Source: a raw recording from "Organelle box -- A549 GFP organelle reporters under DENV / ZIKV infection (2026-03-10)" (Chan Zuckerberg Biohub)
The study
Live A549 human lung adenocarcinoma cells, each well carrying one GFP-tagged organelle marker, are imaged in 3D every 6 h on a spinning-disk confocal in two uninfected wells, a dengue-infected well and a Zika-infected well.

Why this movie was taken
It is one of 16 fields from dengue well C5, part of a collection comparing organelle markers with and without infection. It was not chosen for what it shows and may be uneventful. Left: GFP-tagged G3BP1, a marker for stress granules, as a maximum projection that may not span the cells' whole depth (gamma 0.7, fixed contrast; the brightest parts can saturate). Right: one plane of label-free phase, reconstructed from brightfield. There are only 4 frames, at 0, 6, 12 and 18 h after the first; filming began a few hours after virus was added, exact delay and dose not given. 0.353 µm per pixel. No channel reports which cells are infected. Cells can move, divide or detach unseen between frames; bleaching, drift and focus are uncorrected. Fields of one well may overlap and are not independent replicates.

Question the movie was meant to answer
How is G3BP1-GFP distributed in cells of the dengue well, and do its distribution or the cells' appearance and number change over 18 h, compared with uninfected and Zika wells?

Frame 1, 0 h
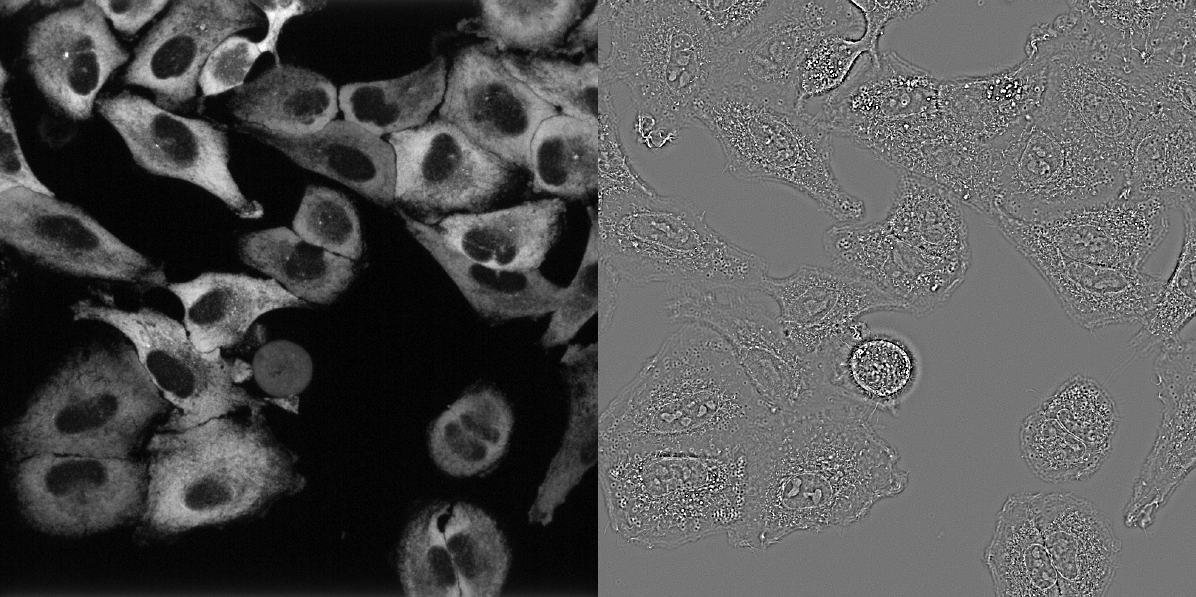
G3BP1 is a cytoplasmic RNA-binding protein and the main nucleator of stress granules. In well-fed, translating cells most mRNA is held on ribosomes and G3BP1 stays dispersed. When stress kinases phosphorylate eIF2α and initiation stalls, mRNA runs off polysomes, and G3BP1 dimers crosslink it into micrometre-scale condensates. Dengue replicates its RNA on remodelled ER membranes, and its double-stranded RNA can trigger the kinase PKR. In other work, however, flaviviruses often limit granule assembly, and dengue-2 non-coding RNA binds G3BP1. The experiment therefore asks whether G3BP1 condenses, stays dispersed or relocates.

At this point, a few hours after virus addition, the A549 cells look largely unstressed. G3BP1 fills their cytoplasm diffusely and is largely excluded from their nuclei. Some cells carry a few tiny puncta, several beside the nucleus, but none shows the many large granules of an acute stress response. Brightness differs between neighbours, probably reflecting expression level and cell thickness. The subconfluent cells are mostly spread and adherent, and closely apposed pairs suggest recent division. One cell has rounded up, with G3BP1 throughout and no excluded nucleus, so its nuclear envelope has probably broken down for mitosis, though a dying cell is possible. Nothing here identifies infected cells.

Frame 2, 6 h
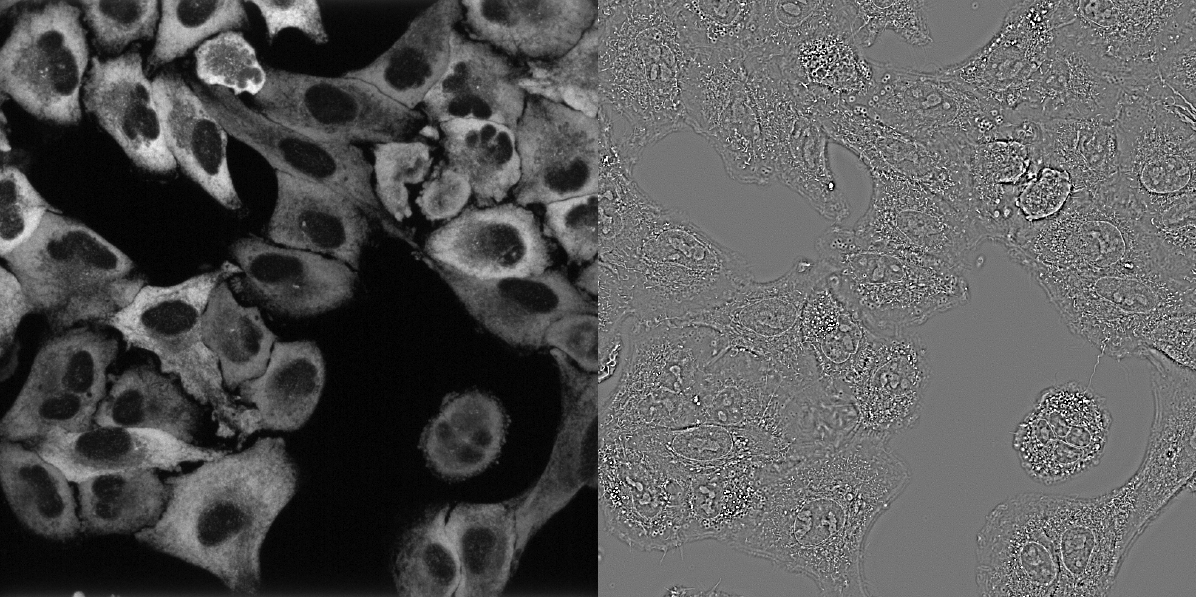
The cells still show no broad stress-granule response: G3BP1 remains dispersed through the cytoplasm and largely excluded from intact nuclei, with only sparse small puncta, some beside the nucleus. Uninfected cells carry similar specks, so these need not reflect virus. Dispersed G3BP1 shows that little mRNA has condensed with it, but not that translation is intact: in other work dengue repressed translation in A549 and Huh7 cells, and infected Huh7 cells lacked stress granules [PMC5225315]. Low infection, an early stage, or viral suppression of granule assembly could each give this picture, and the marker cannot separate them.

The culture is growing and rearranging. Two spread, similarly dim cells now lie side by side where the rounded cell was, which supports mitosis over death, although the division itself fell between frames. The neighbouring group contains more, smaller cells, probably through division and migration.

A few cells may be unwell. One contracted, bright, ragged cell has granular phase texture, but a shrunken bright cell already stood there at 0 h, so virus need not be the cause. Two compact refractile bodies with ragged margins have appeared among the spread cells. They could be dying, but rounding or recently divided cells would look similar. The lobed nucleus beside them is no sign of damage, because lobed nuclei are also common in uninfected cells.

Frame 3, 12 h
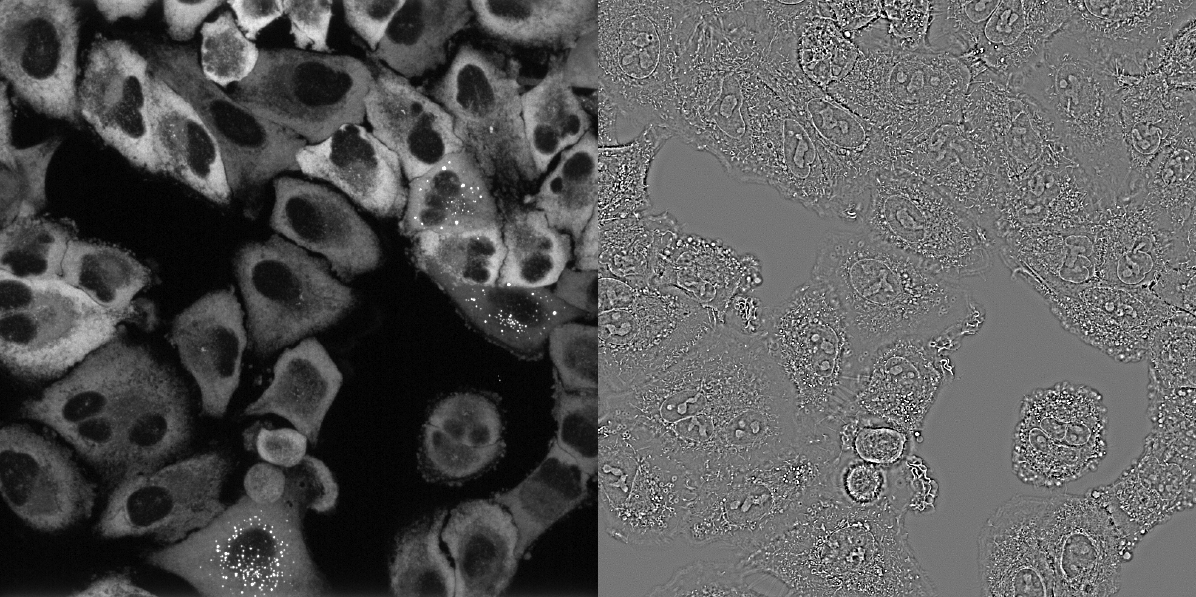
G3BP1 granules have now assembled in three cells. Each carries bright puncta clustered around or over the nucleus, about a hundred in the fullest and roughly twenty in the sparsest, while diffuse G3BP1 remains between them. Most puncta are round and about 0.7 µm wide, close to the resolution here. Their neighbours stay diffuse, and three fields from the uninfected wells contain no such cell at this time, which suggests a cell-by-cell trigger linked to infection, although infected cells are unmarked.

Two dsRNA responses could produce these granules. PKR can stall initiation, so that mRNA released from polysomes condenses with G3BP1 into stress granules; in A549 cells dengue-4 raised phosphorylated eIF2α through PKR only after 12 h of infection [PMC10653888]. RNase L can instead cut host mRNA, leaving smaller, rounder G3BP1 bodies that need neither PKR nor G3BP1, and wild-type A549 cells make these in response to dsRNA [PMC10830107]. The small round puncta fit RNase L bodies at least as well, but size alone cannot decide. Granules can form and dissolve within the 6 h gap, so their onset and lifetime are unknown.

The granule-bearing cells remain spread and adherent, so condensation has not brought visible collapse. In one granule-free cell G3BP1 forms a smooth oval domain in a nuclear notch, within a mottled, dimmer zone. Next to the fullest granule-bearing cell lie two compact, rounded, refractile bodies about 14-17 µm across, which could be detaching, dying or recently divided cells. The ragged crescent beside them resembles the ruffled margins of healthy uninfected cells. The isolated multilobed cell is still granule-free, and a thin dark seam across it suggests two apposed cells.

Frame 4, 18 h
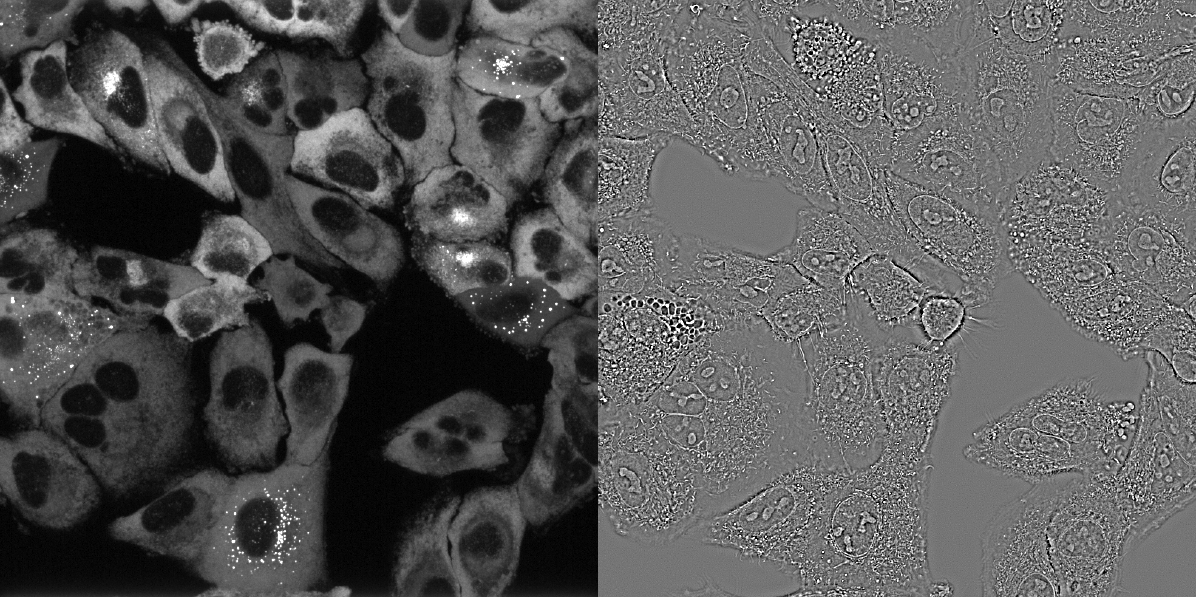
The G3BP1 response has spread to more cells, and bright puncta across the field have risen from about 200 to 280. The lower granule-bearing cell and one on the right still hold scattered granules, and two cells at the left edge now carry them too, so the condensates are sustained or recurrent. About six other cells gather G3BP1 into a dense juxtanuclear patch, often in a nuclear indentation. The two forms overlap: one patch resolves into crowded granules with others scattered around it, and another has small satellites. One patch lies where its cell had only a smooth domain at 12 h, so it probably built up in place.

Two further cells, one of them next to that patch-bearing cell, now show smooth round domains about 10 µm across beside the nucleus, ringed by dimmer cytoplasm, which may be an earlier stage. Flavivirus replication membranes accumulate perinuclearly in other work, and G3BP1 is found with Zika replication complexes [PMC6613768], so it might be binding viral RNA here. Granules crowded near the centrosome or an aggresome would look similar.

One left-hand granule-bearing cell is also strongly vacuolated, suggesting stressed endomembranes. Many neighbours remain diffuse. The two refractile bodies are no longer in place, but two small, angular cells, one strongly refractile with retraction fibres, now lie within about 60 µm and may be the same ones or a newly divided pair. The isolated multinucleate cell or pair has spread out, so it was not dying. Three uninfected fields show neither granule-rich cells nor dense patches at this time, whereas a second dengue field and a Zika field show both. This favours virus as the driver, although each condition is a single well or two.

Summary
G3BP1 reports disturbed mRNA handling: while mRNA stays on ribosomes it remains dispersed, and when initiation fails or RNase L cuts mRNA it collects in granules. At 0 and 6 h, the A549 cells kept G3BP1 diffuse in the cytoplasm, with only sparse specks like those of uninfected cells. By 12 h, three spread cells had assembled many small granules while their neighbours had not, which points to a trigger within individual cells. At 18 h, scattered granules persisted or recurred in at least two cells and had appeared in further ones, including two at the left edge. About six other cells held a dense juxtanuclear patch of G3BP1, in one case visibly a crowd of granules. Most cells were still diffuse. Meanwhile the culture became more crowded, probably through division and migration, despite a few shrunken or rounded cells. Dengue dsRNA acting through PKR could explain the late granules as stress granules. RNase L is an equal candidate, because wild-type A549 cells answer dsRNA with small round RNase L bodies [PMC10830107] and dengue-infected A549 cells often activate RNase L [PMC8177694]. Infection, translation, eIF2α phosphorylation and mRNA decay were not measured.

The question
G3BP1 in this dengue-well field is mainly cytoplasmic and diffuse, and its distribution changes in a minority of cells: little condensation at 0 and 6 h, granules in three cells at 12 h, and granules or juxtanuclear patches in more cells at 18 h. Bright puncta in the field number about 40, 45, 200 and 280. In three fields from the two uninfected wells they stay between about 10 and 50, and no cell becomes granule-rich or gains a dense patch. A second dengue field and a Zika field follow the dengue pattern, reaching about 380 and 310 puncta, with a few granule-bearing cells already at 6 h. The late condensation is therefore associated with infected wells and not clearly specific to dengue. Crowding also increases in uninfected wells: the cell-covered area rises from about half to two thirds of this field, and most cells stay spread, so no large cell loss is visible. Few fields, one well per virus, 6 h gaps and no infection marker mean that rates, infected fractions and cause remain open.

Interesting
1. The juxtanuclear patch may develop through stages. One cell had a smooth oval G3BP1 domain in a nuclear notch at 12 h and a dense patch there at 18 h, when two other cells showed ringed smooth domains. An uninfected cell had a rounded juxtanuclear domain too, but dimmer than its cytoplasm, so the organelle may be normal and its G3BP1 enrichment new. Scattered granules could also feed a patch: on the right, a patch-bearing cell lies where a granule-bearing one was, but its identity is uncertain. Imaging every few minutes, with stains for dengue dsRNA, NS3, a centrosome marker and eIF3, would separate these.

2. The granules may be RNase L bodies instead of stress granules. Most are round and only about 0.7 µm wide, near the resolution here. Repeating the infection in RNase L-knockout and PKR-knockout A549 cells, with eIF3 staining and GAPDH mRNA counts, would decide.

3. One granule-bearing cell is heavily vacuolated at 18 h. Flaviviruses can cause ER-derived vacuoles in other work, so mRNA and membrane stress may coincide. The vacuoles are clear, but the link rests on one cell. ER and lysosome markers plus viral antigen staining would test it.

4. Deeply lobed nuclei are A549 background here, because they are common in the uninfected wells. One spread cell with three separate nuclei stays granule-free at 12 and 18 h; failed cytokinesis or fusion could produce it.

